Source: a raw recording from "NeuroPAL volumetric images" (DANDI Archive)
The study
A shared corpus of whole-brain images of young adult C. elegans, collected to help develop automatic neuron identification. NeuroPAL worms carry a multicolour code for naming neurons; it was imaged separately and is not shown here.

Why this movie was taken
It is one calcium recording of many, not chosen for what it shows. A young adult hermaphrodite, strain OH16230, is immobilized in a microfluidic chip. Neuronal nuclei carry GCaMP6s (grey; a nucleus brightens when its neuron's calcium rises). One panel, nose to the right: the dense cluster is the head ganglia, and the row of nuclei running left is the ventral nerve cord. Spinning-disk confocal; each frame is a maximum projection of 12 planes 1.5 µm apart, so nuclei at different depths can overlap. Taken at 3.3 volumes/s, two volumes averaged per frame (about 0.6 s); 198 frames, 0 to 119.4 s, from minutes 2 to 4 of a 15 min recording. Pixels 0.321 µm. Fixed contrast, gamma 0.7; motion and bleaching not corrected. No stimulus is logged; the generic session description mentions optogenetics, but no event is stored. The view may be rotated or mirrored.

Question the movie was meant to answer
Does the brightness of individual nuclei change over these two minutes without a logged stimulus, and if so which, when, and together or separately?

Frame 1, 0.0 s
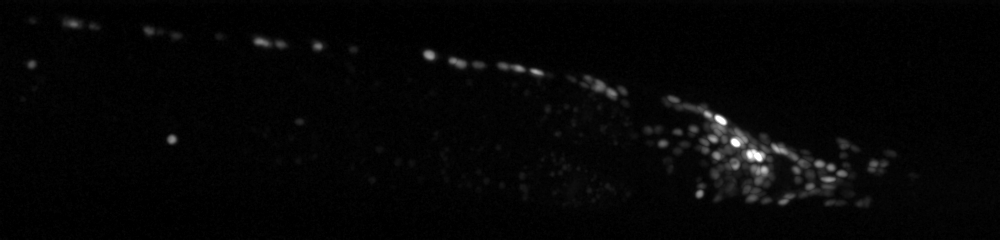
The nervous system of this worm is a fixed set of 302 neurons, and the recording covers much of it: the head ganglia around the nerve ring, and the motor neurons strung along the ventral cord. When a neuron depolarizes, calcium enters mainly through voltage-gated channels; the rise reaches the nucleus, where GCaMP6s reports it with a smoothing lag of seconds. Axons and synapses stay dark, so the nucleus-poor gap among the head nuclei is probably nerve ring neuropil and pharynx.

In other immobilized worms, the brain keeps cycling through motor commands without movement: reversal neurons such as AVA, AVE and RIM rise together with A-type motor neurons, alternating with forward neurons such as AVB and RIB and B-type motor neurons. The recording tests whether such spontaneous, coordinated switching happens here.

At the start, brightness is very uneven. A few head nuclei, one along the ventral edge and several deeper, are at the top of the display range, while most neighbours are dim; the cord also mixes bright and faint cells. Those bright neurons may hold high calcium, but reporter expression, depth and overlap also set brightness, so one frame cannot assign a command state. Only changes within the same nucleus will reveal activity.

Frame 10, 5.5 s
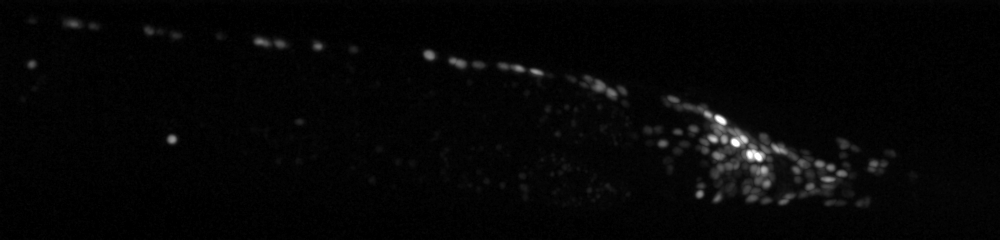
Calcium is already changing in a few head neurons without a logged stimulus, and the rises are staggered rather than simultaneous. Two small neurons deep in the dorsal part of the ganglion begin to brighten by about 2 s, the cell on the front side of one saturated neuron by about 3 s, and two cells behind that neuron only by about 4 to 5 s; most are still climbing at 5.5 s. Their neighbours keep their place, which argues against motion or a focus shift. One deep, ring-like nucleus fades over the first 3 s, probably as its own calcium falls.

A sequence like this suggests one set of neurons recruiting the next through synapses or gap junctions, perhaps the onset of a network transition, but slow nuclear GCaMP6s blurs the order and position alone does not name the cells.

Several ventral cord motor neurons meanwhile fade by roughly 10 to 25%, while others, and an isolated midbody nucleus, hold steady. That is not what general bleaching would do; excitation to one set of motor neurons is probably already easing. The saturated nuclei could be changing unseen.

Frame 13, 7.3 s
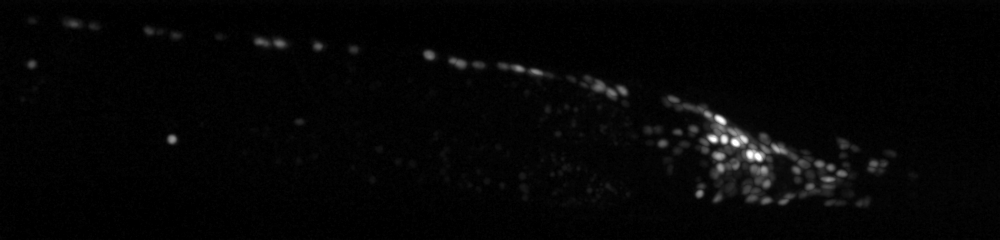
The calcium rise is now spreading beyond the first few head neurons, and the motor system is taking part. Two adjacent neurons just behind a saturated cell climb steeply from mid-grey to near the top of the display range, and deeper ones become clearly brighter, so calcium entry is still outpacing its removal. The cell on the front side of that saturated neuron, which started earlier, has nearly levelled off. The ventral-edge neuron begins to dim.

The ventral cord changes in opposite directions at once. The neuron at its front end doubles, and at least one farther back brightens clearly, while at least half a dozen others along the cord keep fading by another fifth or so. Because still other cord nuclei hold steady, a uniform focus change is unlikely. Opposite changes are what a motor command switch would produce, with command interneurons exciting one motor neuron class as the opposing class falls silent. The direction, forward or reversal, remains open because neither the head cells nor the motor neurons are identified.

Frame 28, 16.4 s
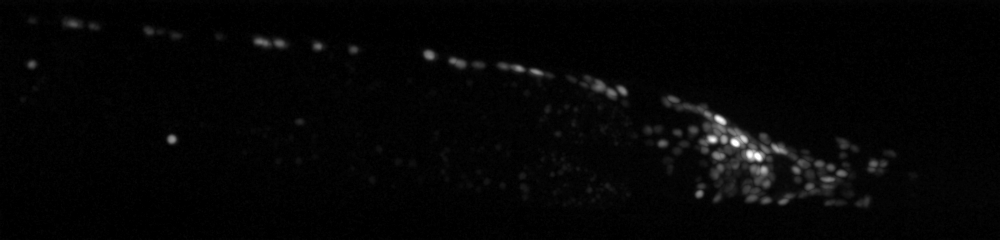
The network now completes a brief state and leaves it: the head neurons that rose together finish a shared calcium event, while an opposed group in head and cord does the reverse. The two neurons behind the saturated cell and the one in front of it stay high until about 13 s, then decline by 16.4 s. The nearer of the rear pair falls first and furthest, to mid-grey. Calcium entry has probably dropped as they repolarize, leaving pumps to clear it.

The ventral-edge neuron loses more than a third of its signal during this plateau and is recovering by 16.4 s. The formerly saturated neuron between the active cells does the same, apparently more weakly, though clipping hides part of its fall. Because adjacent nuclei move oppositely without shifting, bleaching or defocus is unlikely.

The front ventral cord neuron peaks near 11 s and is fading by 16.4 s. A whole set of other motor neurons dips to its lowest level between about 10 and 12 s, some to half their starting brightness, and then brightens again, tying motor output to the head event. Elsewhere, reversal and forward circuits alternate like this through reciprocal inhibition (PMC5780044), but without identities I cannot say which group is which.

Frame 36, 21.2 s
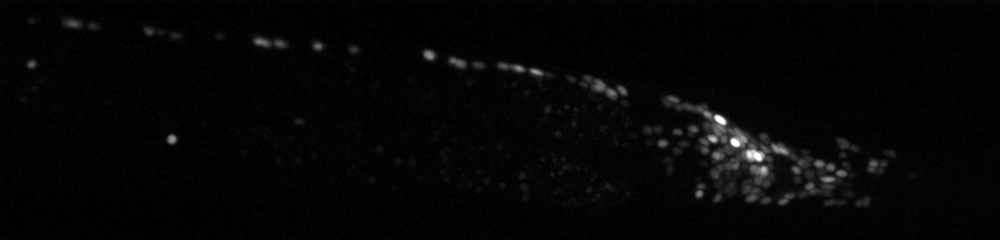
The head neurons that rose together are now returning toward rest, and the opposed group takes back its earlier place. The far cell of the rear pair, still bright at 16.4 s, falls steadily to mid-grey by 21.2 s. Its nearer partner and the neuron in front of the saturated cell dim over the same seconds, and deep neurons in the ganglion fall slightly. A decay that slows is what I would expect once calcium entry has largely stopped, leaving pumps and slow GCaMP6s unbinding to set the pace, so the electrical change probably came earlier.

The ventral-edge neuron climbs back to the display limit by about 20 s, and a neuron in front of the nucleus-poor gap brightens by nearly half, so calcium is re-entering the opponents. The saturated neuron stays bright; clipping may hide further rises. The front ventral cord neuron fades further, while most of the motor neurons that had dipped have already recovered and now hold steady. The network has probably settled into the alternate state, though its command remains unidentified.

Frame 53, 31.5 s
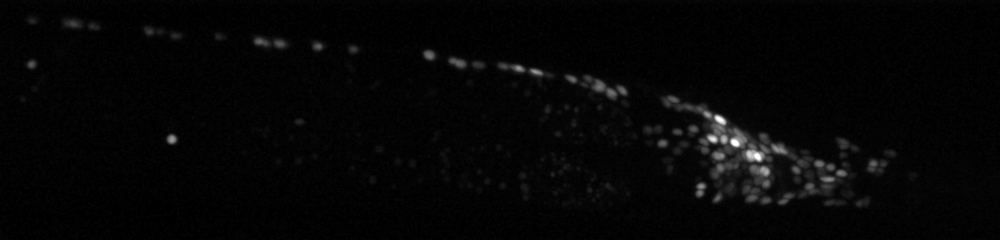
The network held its alternate state for about 8 s, then began switching back, with many of the same neurons rising again. Until about 27 s the pair finishes its decay while a neuron just behind the ventral-edge cell gains about 40%, so the opposing group is still building. By about 30 to 31 s the rear pair behind the saturated neuron starts to brighten together, the nearer cell gaining the larger fraction, along with several deeper neurons in the dorsal ganglion. Calcium must have started entering them within a second or two of each other, fast for a nuclear signal that lags voltage.

The ventral-edge neuron dims as they rise, and the saturated neuron seems to dip slightly, repeating the earlier opposition. The front ventral cord neuron reappears. One a few cells behind it, silent in the first episode, triples in about two seconds, while other cord neurons fade.

This recurrence without a logged stimulus strengthens the case for a coordinated, internally generated state over coincidental single-cell activity. Recurrent excitation and gap junctions probably recruit the group, while inhibition silences its opponents; whether it commands reversal or forward movement remains unresolved.

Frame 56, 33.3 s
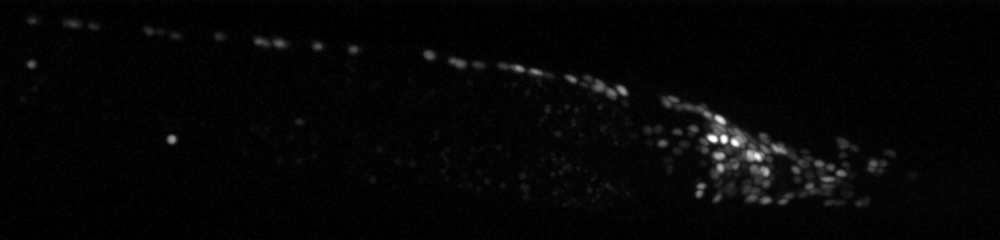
The network is re-entering much of the state seen around 10 s, but not an exact copy of it. Of the rear pair, the nearer cell rises from mid-grey to near the display limit by 33.3 s, joining its already bright partner, so calcium entry still far exceeds removal. Two deeper neurons dorsal to them nearly double or rise by half. The neuron in front of the formerly saturated cell, among the first to rise in the earlier episode, stays low this time, so it is not a fixed member of the group.

Over the same two seconds the formerly saturated neuron begins to lose brightness, and the ventral-edge neuron and the bright cells beside the nucleus-poor gap fall more clearly. Rise and fall overlap too closely to say which leads. Reciprocal inhibition would explain this, as would a shared input with opposite effects; the falls probably lag the electrical change because calcium clearance and GCaMP6s unbinding are slow.

In the ventral cord, the foremost neuron brightens strongly while several farther back fade by about a quarter. The opposition thus probably reaches the motor neurons, although their classes remain unknown.

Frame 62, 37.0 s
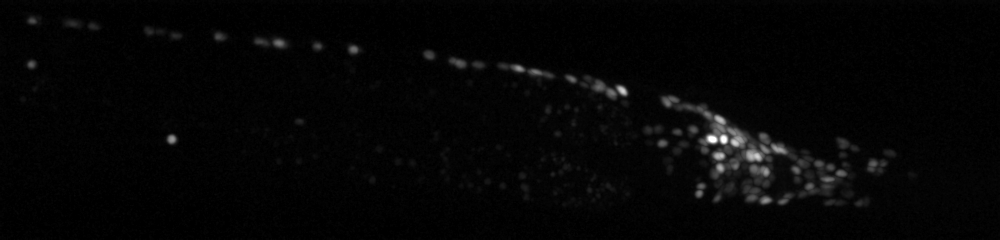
The network has settled into the state it re-entered near 31 s, and the opposing neurons are shutting down gradually. The rear pair stays at the display limit, so their calcium remains high, though clipping hides whether it is still climbing. Meanwhile the formerly saturated neuron in front of them loses at least a quarter of its signal and is still falling at 37.0 s. The ventral-edge neuron and the bright cell beside the nucleus-poor gap fade by similar fractions alongside it. Such a slow fall fits calcium clearance and GCaMP6s unbinding after calcium entry has dropped, probably through sustained inhibition or lost excitation.

The ventral cord now joins more clearly: its foremost neuron keeps brightening by about half, and at least four well-separated neurons farther back also rise, two of which had shown almost no response in the first episode. Cells between and behind them dim by a quarter or more. Scattered rises among fading neighbours fit recruitment of one motor neuron class, since A- and B-type neurons are interspersed along the cord. This strengthens the link between head state and motor output, but not whether it commands forward or reversal.

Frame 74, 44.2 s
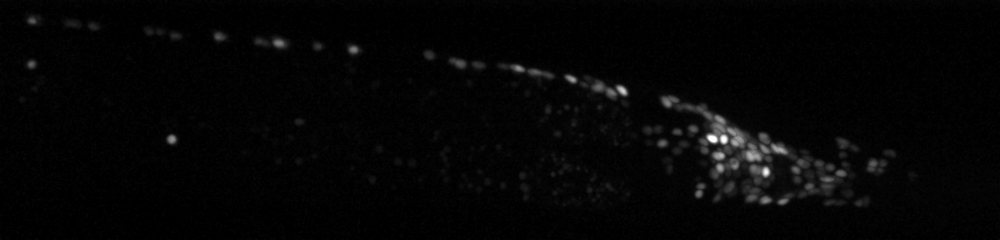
The network stays in its current state, but individual neurons are now changing within it. The rear pair remains at the display limit, while the formerly saturated neuron in front of them and the ventral-edge neuron keep fading by about a quarter to a third, so the opposition deepens.

Against this background, one neuron just behind the nucleus-poor gap begins to brighten by about 38 to 39 s and roughly doubles by 44.2 s, the steepest part before about 41 s, while its immediate neighbour barely changes. Sustained calcium entry in that cell explains this better than motion or focus. It had made a smaller rise with the switch near 31 s and then sagged, so this larger event is probably delayed input or its own rhythm nested within the state, as some head motor neurons have in other worms.

In the ventral cord, a neuron a few cells behind the foremost one brightens over the same seconds, from about 38 s to a plateau near 41 s, while the foremost stays bright. That motor neuron also rose near 31 s and sagged with the head cell. Two shared events make a common input or a direct coupling likely, though timing alone cannot tell which.

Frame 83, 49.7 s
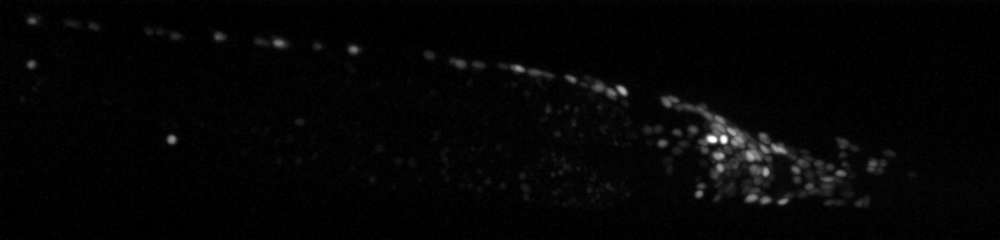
The network holds its state while the late-joining neuron ends its own calcium event, so that cell is not simply locked to the rear pair. The rear pair stays at the display limit, and the formerly saturated neuron in front of them keeps declining slowly. The neuron just behind the nucleus-poor gap loses about 40% of its signal by 49.7 s, with most of the fall after about 46 s. Calcium entry there has probably dropped, leaving clearance to dominate.

In the ventral cord, the neuron a few cells behind the foremost falls by the same fraction over the same seconds. Having risen together and now fallen together, these two probably share an input or are coupled. The foremost neuron also starts to lose brightness, by nearly a fifth.

A ring-like neuron dorsal to the pair fades earlier, losing about half its brightness by about 47 s, as does a deeper cell beneath it. Near the dorsal edge of the ganglion another neuron goes the other way, nearly doubling from about 45 s. These staggered changes in different directions suggest separate inputs rather than a command switch.

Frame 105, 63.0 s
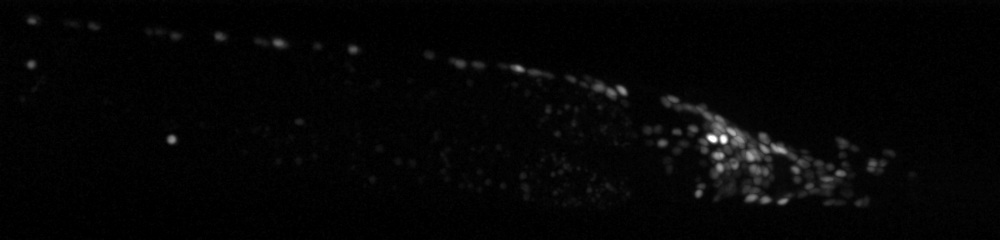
The network is holding one command state, now for about 30 s, far longer than the first episode, which lasted roughly 10 s. The rear pair stays near the display limit throughout, and the formerly saturated neuron in front of them settles at a low, steady level by about 60 s, so neither side shows a switch. Persistence like this probably needs continuing calcium entry, sustained by recurrent excitation or plateau-like depolarization, since a passive GCaMP6s tail would have faded by now.

The late-joining neuron finishes its decay, down to about a quarter of its peak by 63 s without rising again, and its ventral cord counterpart decays with it. The dorsal-edge neuron that rose near 45 s peaks near 54 s and falls back. The ring-like neuron dorsal to the pair partly recovers by about 60 s, then weakens slightly, so it too varies within the state.

In the ventral cord, the foremost neuron loses about a third of its signal, and several other motor neurons active in this state also fade, while the rear pair does not visibly change. Motor output is therefore probably shaped by adaptation or local input as well as by the command state, although clipping could hide a parallel decline in the pair.

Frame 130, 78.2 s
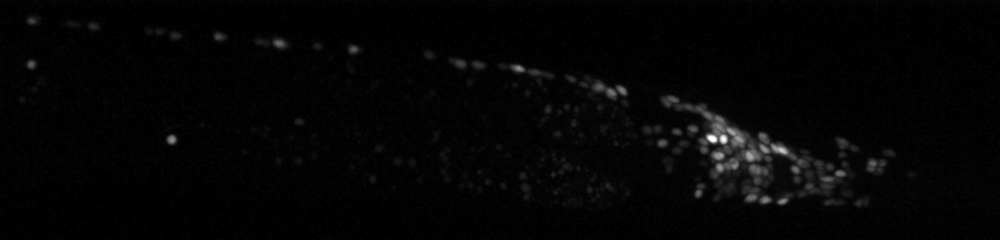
The network still holds the state it entered near 31 s, with no full switch after more than 45 s. The farther cell of the rear pair stays at the display limit; the nearer one sags by about a tenth from about 70 to 76 s and recovers by 78.2 s, so its drive may be wavering. The opponents give no sign of release: the ventral-edge neuron, the formerly saturated neuron and the silenced set of cord motor neurons all stay flat at their low level.

A neuron on the ventral side of the nucleus-poor gap is the steady exception, gaining about a quarter over this interval. Since neither group moves with it, it probably follows its own slowly building input. The foremost ventral cord neuron makes a small rise near 69 s, together with a brief event in another motor neuron farther back, and then declines by about a third, close to its neighbour behind. Less excitation of the active motor neurons could precede a transition, or could be adaptation.

The ring-like neuron dims and returns repeatedly without a sustained trend. Its neighbours do not flicker with it, so irregular activity of its own is a more likely cause than movement.

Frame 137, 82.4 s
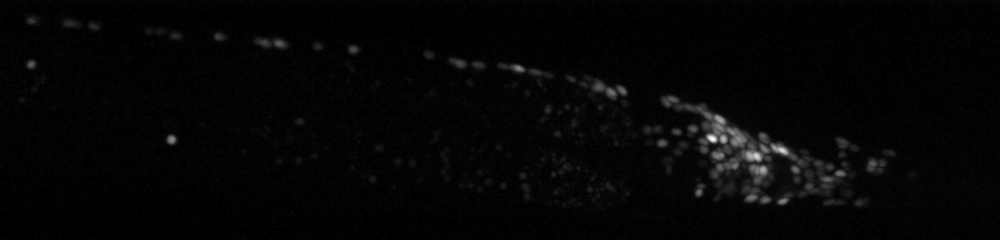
The network is now leaving the state it had held since about 31 s. The nearer cell of the rear pair starts to fade by about 79 to 80 s and reaches mid-grey by 82.4 s, while its partner stays near the display limit until about 81 s and has dimmed only slightly. The nearer cell also led the decline after the first episode, so the pair probably repolarizes in a repeatable order, although clipping may hide an earlier fall in the partner.

Two neurons next to the nucleus-poor gap more than double from about 81 s, and the ventral-edge neuron rises more modestly. These cells had faded when the pair's state began, so calcium is re-entering the old opponents while it clears from the pair's group, as expected if they are released from inhibition. The formerly saturated neuron has barely moved, so the opponents do not return as one.

At least four widely separated ventral cord neurons, nearly silent since the last switch, also start to brighten as some that were active fade, so the switch reaches the motor neurons almost at once. Its direction remains unresolved.

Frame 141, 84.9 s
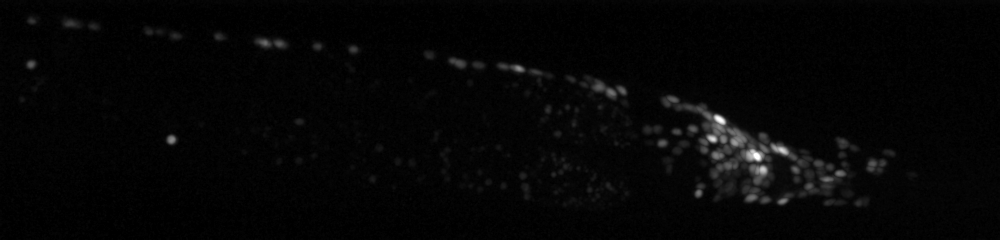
The opposing head neurons keep gaining calcium as the old group loses it, so the switch that began near 80 s is now well under way. The neuron along the ventral edge nearest the rear pair nearly doubles and is close to the display limit by 84.9 s. Of the cells rising next to the nucleus-poor gap, the brightest approaches the limit by about 83.6 s, and a close neighbour doubles too. The formerly saturated neuron starts to follow, more slowly. Calcium entry is therefore still outpacing clearance in these cells.

The far cell of the rear pair now fades smoothly, while its nearer partner, already mid-grey, loses another third. This supports the repeatable order of decline. The ring-like neuron dorsal to the pair also dims, along with some adjacent cells. Release from inhibition probably drives the rising cells, though shared input with opposite effects remains possible.

Ventral cord motor neurons take part, from a low level: at least five separated cells gain a third or more, while several that were active during the pair's state fade by about a tenth to a quarter. Their changes are small beside those in the head, but their consistent opposition supports a motor command switch.

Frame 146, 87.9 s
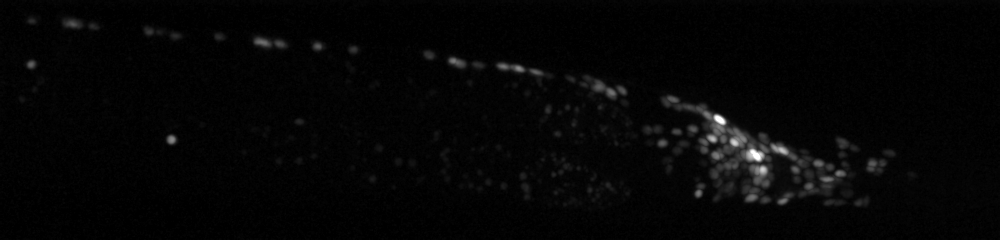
The network is consolidating the opposite state, with the ventral cord following the head by a few seconds. Beside the nucleus-poor gap, the close neighbour of the saturated neuron keeps climbing and nears the display limit by about 86.7 s, while the formerly saturated neuron farther back rises by about half and is still climbing. The ventral-edge neuron reaches the limit by about 86 s, so any further rise there is hidden. A bright neuron at the ventral side of the gap, which had been climbing slowly before the switch, now starts to fade, as does the far cell of the old pair, its slowing decline consistent with calcium clearance.

Along the cord, at least five separated motor neurons roughly double, toward its front and farther back, while the foremost cell and others active in the previous state weaken by about a fifth. They pass half their rise near 86 s, about 2 to 4 s after the first head cells. The delay probably reflects command input building downstream, and slow nuclear GCaMP6s may add to it. One motor neuron partway along the cord remains dim. Forward or reversal still cannot be assigned.

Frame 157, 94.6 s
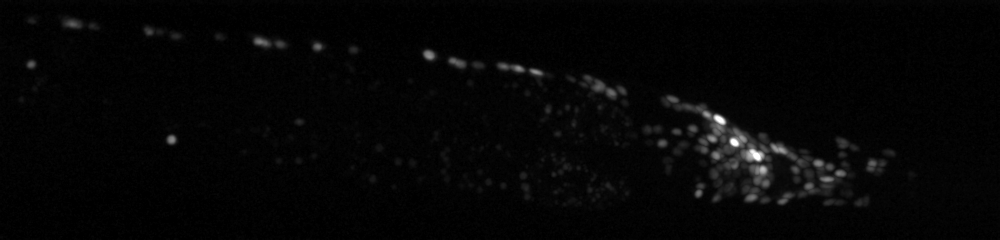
The network completes its new activity pattern with two late members, one in the head and one in the ventral cord. Between the saturated ventral-edge neuron and the bright cells beside the nucleus-poor gap, the formerly saturated neuron, already climbing slowly, reaches the display limit by about 93 s. It lies just in front of the old rear pair, which keeps fading, so it is an opponent of that pair rejoining its own group. Its neighbours keep their places, so calcium entry explains this better than motion. A neuron just behind the ventral-edge cell rises by half in the same seconds.

One motor neuron partway along the cord, dim at 87.9 s, nearly quadruples, passes half its rise by about 90 s and is among the cord's brightest cells by about 92 s. A cell nearer the front rises more slowly, the motor neurons that rose earlier level off or fall slightly, and those of the previous state continue to fade. Such delayed, selective recruitment suggests a higher threshold or delayed input, perhaps shared with the late head cells, but common timing is not proof of a connection.

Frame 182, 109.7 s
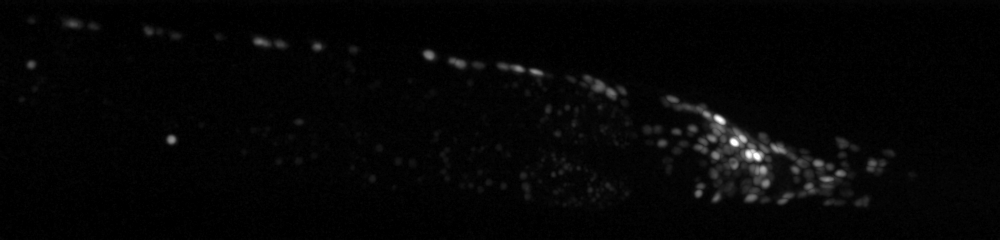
The network keeps its new state through this interval, but after about 104 s a set of neurons rises as if another transition were starting. The neuron just behind the saturated cell beside the nucleus-poor gap climbs by half and nears the limit by 109.7 s. The cell in front of the neuron recruited near 91 s gains about half, and two small neurons deep in the dorsal ganglion brighten as well. Those last three also led the first episode, at 2 to 4 s. The ventral-edge neuron, until now at the display limit, falls by about a tenth over the same seconds. Because the saturated cells keep their shape and place, a focus change is an unlikely cause.

The old rear pair stays low, however, and no cord set takes over, so this is probably a partial event, in which the early neurons become active without recruiting the rest. Meanwhile the close neighbour that rose near 86 s fades slowly throughout, and the ring-like neuron weakens and returns by itself. In the ventral cord, the motor neuron recruited near 90 s loses some brightness while most others drift down only slightly, so motor command does not clearly change.

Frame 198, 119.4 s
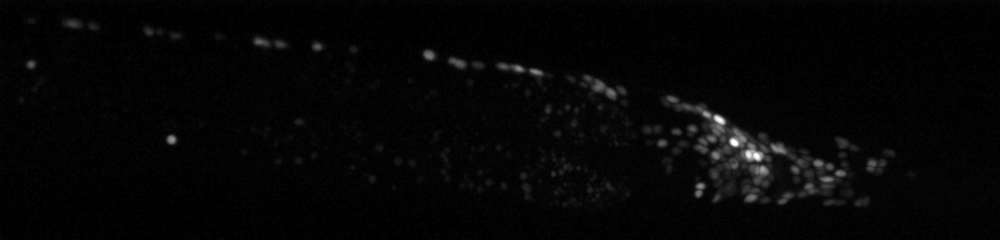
The network ends the recording in the state it entered near 80 s, after the partial event that began near 104 s collapses. The cell in front of the neuron recruited near 91 s peaks near 111 s and loses nearly half its signal by 119.4 s, and a deep dorsal neuron falls by more than half, mostly between about 111 and 116 s. The ventral-edge neuron reaches its low point near 112 s and partly recovers, so the group opposing it gained ground only briefly. The neuron recruited near 91 s and the bright cell beside the nucleus-poor gap stay near the display limit, and the cell just behind the latter falls only slightly, so calcium entry there has probably been sustained.

One of two adjacent neurons at the dorsal rear of the ganglion more than doubles from about 117 s, as a separate event. The ventral cord stays nearly steady, agreeing that no motor command switch followed.

Over two minutes, then, neurons changed both in opposed groups, with a brief episode from about 4 to 16 s and transitions near 31 and 80 s, and individually. Without identities, neither state can be called forward or reversal.

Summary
In this immobilized worm, the nervous system moved between two persistent, opposed activity patterns. Mutual inhibition, recurrent excitation and gap junctions probably sustain them; reciprocal inhibition between forward and backward circuits is established in other work (PMC5780044), and such patterns in immobilized worms are read as fictive motor commands (PMC6624016). Nuclear GCaMP6s reports calcium with a lag. The worm began with the ventral-edge neuron, several deeper head cells and one set of cord motor neurons bright. From about 4 to 16 s, an adjacent head pair and others rose briefly while the ventral-edge neuron and that cord set dipped, some motor neurons to half; the starting pattern returned by about 21 s. Near 31 s the pair rose again and stayed high for almost 50 s, while the initially bright head neurons faded and one set of cord motor neurons replaced another.

The pair began falling near 80 s as cells beside the nucleus-poor gap and then the ventral-edge neuron recovered. The formerly saturated head neuron and a last cord neuron completed the return by about 93 s. By 119.4 s the pattern closely resembled the start. Individual neurons also had their own events, such as the transient at 38 to 56 s, shared by one head and one cord neuron.

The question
Yes: individual nuclei changed without a logged stimulus, both in groups and separately. The movie answers whether and when clearly, but which only by position. About half of the roughly 118 nuclei followed changed substantially, and one shared pattern accounts for about two thirds of their variation. The frame at 49.7 s is nearly the reverse of those at 0 and 119.4 s: the head pair and one interspersed set of cord neurons are bright, while the ventral-edge neuron and another cord set are dim. The frame at 84.9 s catches a mixture. Return to near the starting pattern argues against bleaching as the cause, and the isolated midbody nucleus varies by only about 10%, arguing against a global illumination or focus change. Another worm of the same set also switches between two opposed groups. Clipping and overlap blur onset order. Without identities, forward and reversal cannot be assigned.

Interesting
1. The switch back was a graded sequence. Cells passed half their rise at about 82 s beside the gap, 84 s at the ventral edge, 86 s in most of the cord, 88 s in the formerly saturated neuron and 90 s in the last cord neuron. The switch near 31 s brought in its head cells within about two seconds. Subgroups may have different thresholds or inputs. Moderately sure. Test: unclipped, tracked traces across many switches in the 15 min.

2. The two episodes recruited different members. A neuron in front of the formerly saturated cell joined the first but not the second; at least three cord neurons joined only the second. Those cord cells were nearly silent 7 s into the first episode but clearly bright 7 s into the second, so duration and slow kinetics alone do not explain it. The opposed cord set dipped in both. Moderately sure. Test: compare membership across all episodes with NeuroPAL identities.

3. Near 104 to 116 s, neurons that led the first episode rose again and the ventral-edge neuron dipped, but the pair stayed low. This may be an incomplete switch. Weakly sure, from one event. Test: look for more such events, then stimulate the identified early cells.

4. The nearer cell of the pair fell first after both episodes, suggesting different inputs, channels or calcium clearance. Weakly sure, from two events with clipping. Test: faster imaging at lower gain.

